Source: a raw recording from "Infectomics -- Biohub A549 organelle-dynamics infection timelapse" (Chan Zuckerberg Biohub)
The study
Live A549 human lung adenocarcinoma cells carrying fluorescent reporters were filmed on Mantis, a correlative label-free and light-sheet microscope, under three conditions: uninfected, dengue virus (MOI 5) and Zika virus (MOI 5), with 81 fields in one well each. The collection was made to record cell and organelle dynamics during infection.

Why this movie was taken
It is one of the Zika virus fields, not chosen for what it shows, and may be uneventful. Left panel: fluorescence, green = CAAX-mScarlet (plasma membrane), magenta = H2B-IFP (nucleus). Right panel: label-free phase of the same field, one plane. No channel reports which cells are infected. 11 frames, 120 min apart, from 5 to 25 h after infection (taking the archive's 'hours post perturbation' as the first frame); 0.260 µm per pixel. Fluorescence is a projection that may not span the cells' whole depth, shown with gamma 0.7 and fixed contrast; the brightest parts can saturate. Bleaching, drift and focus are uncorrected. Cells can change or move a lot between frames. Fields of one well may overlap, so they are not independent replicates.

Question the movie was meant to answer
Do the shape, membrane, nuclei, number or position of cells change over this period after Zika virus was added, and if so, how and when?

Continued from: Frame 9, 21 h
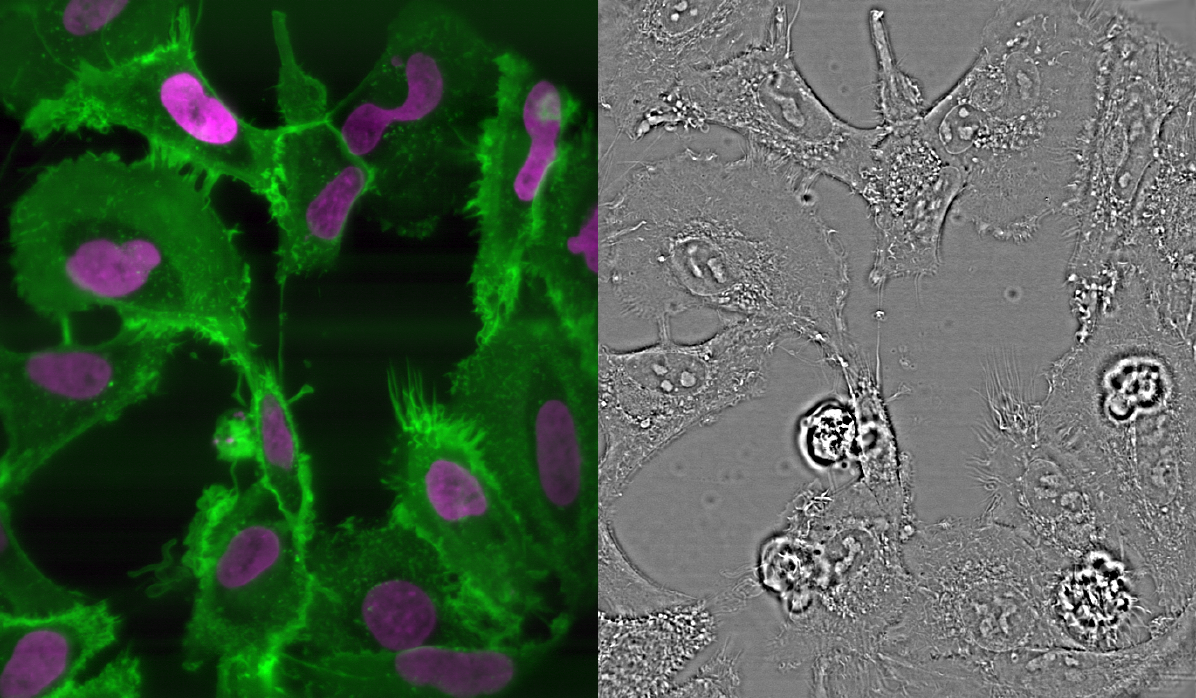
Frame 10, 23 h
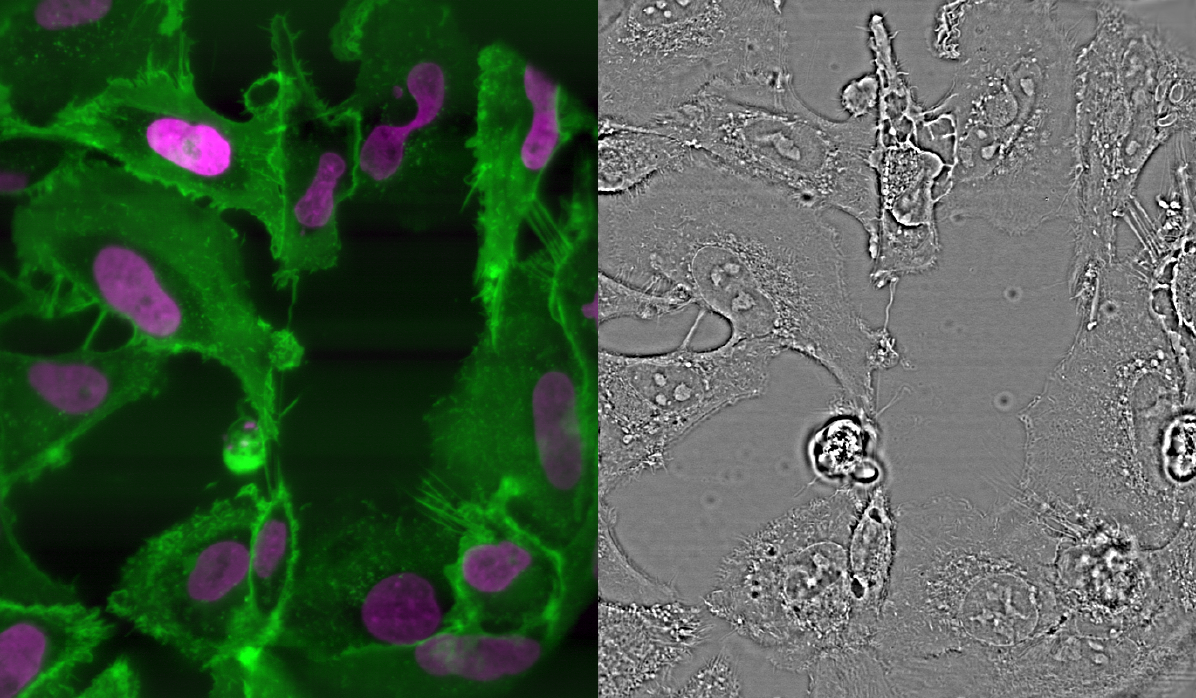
Surviving cells are still crawling and no new death is visible, so the burst at 17-19 h has not continued through 23 h. The lower daughter beside the first corpse has migrated about 30 µm down to the lower cell, leaving fibres in the gap. It is now a narrow, thick-edged spindle with an intact nucleus.

Corpse clearance may have begun. The cell with the once-lobed nucleus has crawled another 20 µm or so onto the lower-right corpse, trailing retraction fibres; its intact nucleus now lies against the granular remains, which are less refractile and partly ringed by its membrane. This looks like engulfment by a neighbour, as airway epithelial cells can do (PMC7448217), though it could simply be lying over the remains. The body on the lower cell is gone as well, and that cell now holds dark granules where it sat; detachment is equally possible. The right-hand corpse has shifted to the field edge, while the first keeps its H2B fragments.

The left cell's kidney-shaped nucleus is again a smooth oval, so this indentation too was reversible. The upper daughter's nucleus has narrowed at a waist amid folded membrane, probably from mechanical squeezing, and keeps a tiny H2B bead at its lower end, perhaps left from the chromatin thread. At upper right, the horseshoe nucleus has stretched to a thin bridge beside its small H2B body; its flat cell argues against mitosis.

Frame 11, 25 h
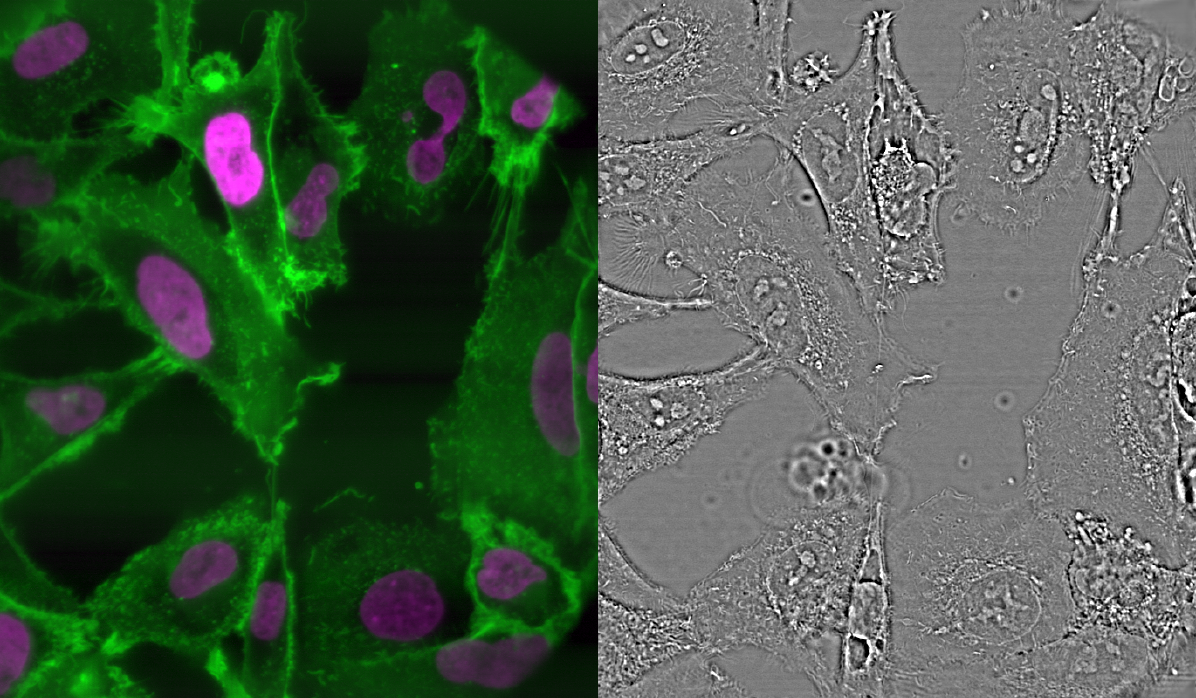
By 25 h the survivors are closing the gap again. The large cell left of the gap has slid into it, its nucleus moving with it, and its ruffling front now reaches the strand rising from the spindle-shaped lower daughter. That daughter's nucleus is flanked by clear, vacuole-like spaces, of uncertain cause. The strongly H2B-labelled cell has swung its long axis downward and lies along the upper daughter, probably steered by contact. At upper right, the long cell that carried the dumbbell nucleus since 11 h has contracted, leaving a thin tail.

The first corpse has probably lifted off rather than been engulfed: its fluorescence has gone, while phase shows a defocused, ringed body. At lower right, the neighbour that crawled onto the blebbed cell's remains still sits there, its intact nucleus pressed against a round, membrane-lined compartment and granular debris. This favours engulfment of the corpse, not recovery of the dead cell, though a large vacuole is not excluded.

The dim dumbbell nucleus of the flat upper-right cell has bent back toward a horseshoe, its small H2B body persisting, which favours deformation over division.

Overall, shape and position changed throughout, four cells probably died between 15 and 21 h, and one probably divided between 17 and 19 h. Without an infection label, Zika's contribution to any single event remains unresolved.

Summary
A549 cells move by extending ruffling actin-based fronts, gripping the substrate and pulling in their rears. H2B-IFP and CAAX-mScarlet show nuclei travelling with their cells, up to 40-50 µm in two hours. From 5 to 11 h, cells crossed open substrate, shed retraction fibres and left crowded neighbours. Around 11-15 h, contact seemed to redirect their fronts, and by 15 h a central cell bridged the gap. By 17 h that cell had probably died by apoptosis: a shrunken, refractile body with H2B fragments took its place. By 19 h there were two more such bodies and a blebbing cell that collapsed by 21 h. Between 17 and 19 h the upper cell very probably divided, leaving two small daughters joined by a long tether that re-spread by 21 h. Through 25 h no further death was evident; survivors kept crawling and began closing the gap, one moved onto a corpse and may have engulfed it, and the first corpse apparently lifted off. Several nuclei notched and then smoothed, showing deformable interphase nuclei. In other work, Zika replicates in remodelled perinuclear ER (PMC13517270) and lowers A549 viability by 24 h (PMC10470596), although another study saw little death in RIG-I-competent A549 cells at low dose (PMC7349056). No step of infection is visible here.

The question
Largely answered for this field, but not for cause. Shape and position changed in every interval, through migration, spreading and retraction. Membrane changes were mainly ruffles and fibres until blebbing and refractile, mScarlet-rich bodies appeared at 17-19 h. Nuclei notched and recovered (13-15 and 19-23 h), while H2B fragments accompanied the probable deaths. Four cells probably died between 15 and 21 h and one probably divided between 17 and 19 h; two-hour gaps could hide other divisions, and cells crossed the field edges, so this is not a net count. Three uninfected fields from another well, filmed the same way, showed similar migration, nuclear notching and division but no comparable burst of strongly refractile bodies; two other Zika fields showed such bodies, increasing mainly by 23-25 h. That makes light damage alone less likely and fits a virus-linked effect, but with one well per condition, differing cell density and no infection label, Zika's role in any one death is unproven.

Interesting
1. Clustered death. Three further cells began dying within one two-hour interval, yet deaths in the other Zika fields came mostly later, so the cluster is probably local rather than a well-wide wave. Confidence is high in the deaths, low in their cause. Test with caspase and viral-antigen markers, 10-min imaging and replicate wells.

2. A division beside a corpse. One nucleus of about 230 µm² was replaced by two smaller ones whose combined H2B signal at 21 h roughly matched it, and a fine H2B thread reached from one daughter toward the tether. Confidence is fairly high in division, moderate in a chromatin bridge. Zika disturbs mitosis in neural progenitors (PMC5180086), but A549 cells may missegregate chromosomes anyway. Test with faster imaging and uninfected division counts.

3. Possible engulfment. A migrating neighbour settled on the blebbed cell's remains by 23 h and had its nucleus against a membrane-lined compartment at 25 h. Confidence is high that this was a neighbour and not recovery, moderate in engulfment. Test with phagosome and lysosome markers in 3D.

4. Two different constricted nuclei. A strongly labelled dumbbell nucleus on the far side and a dim one that bent into a horseshoe beside a small H2B body belong to separate cells. Failed division or inherited A549 abnormality could explain either; confidence in a micronucleus is low. Test with 3D lamin and DNA imaging.

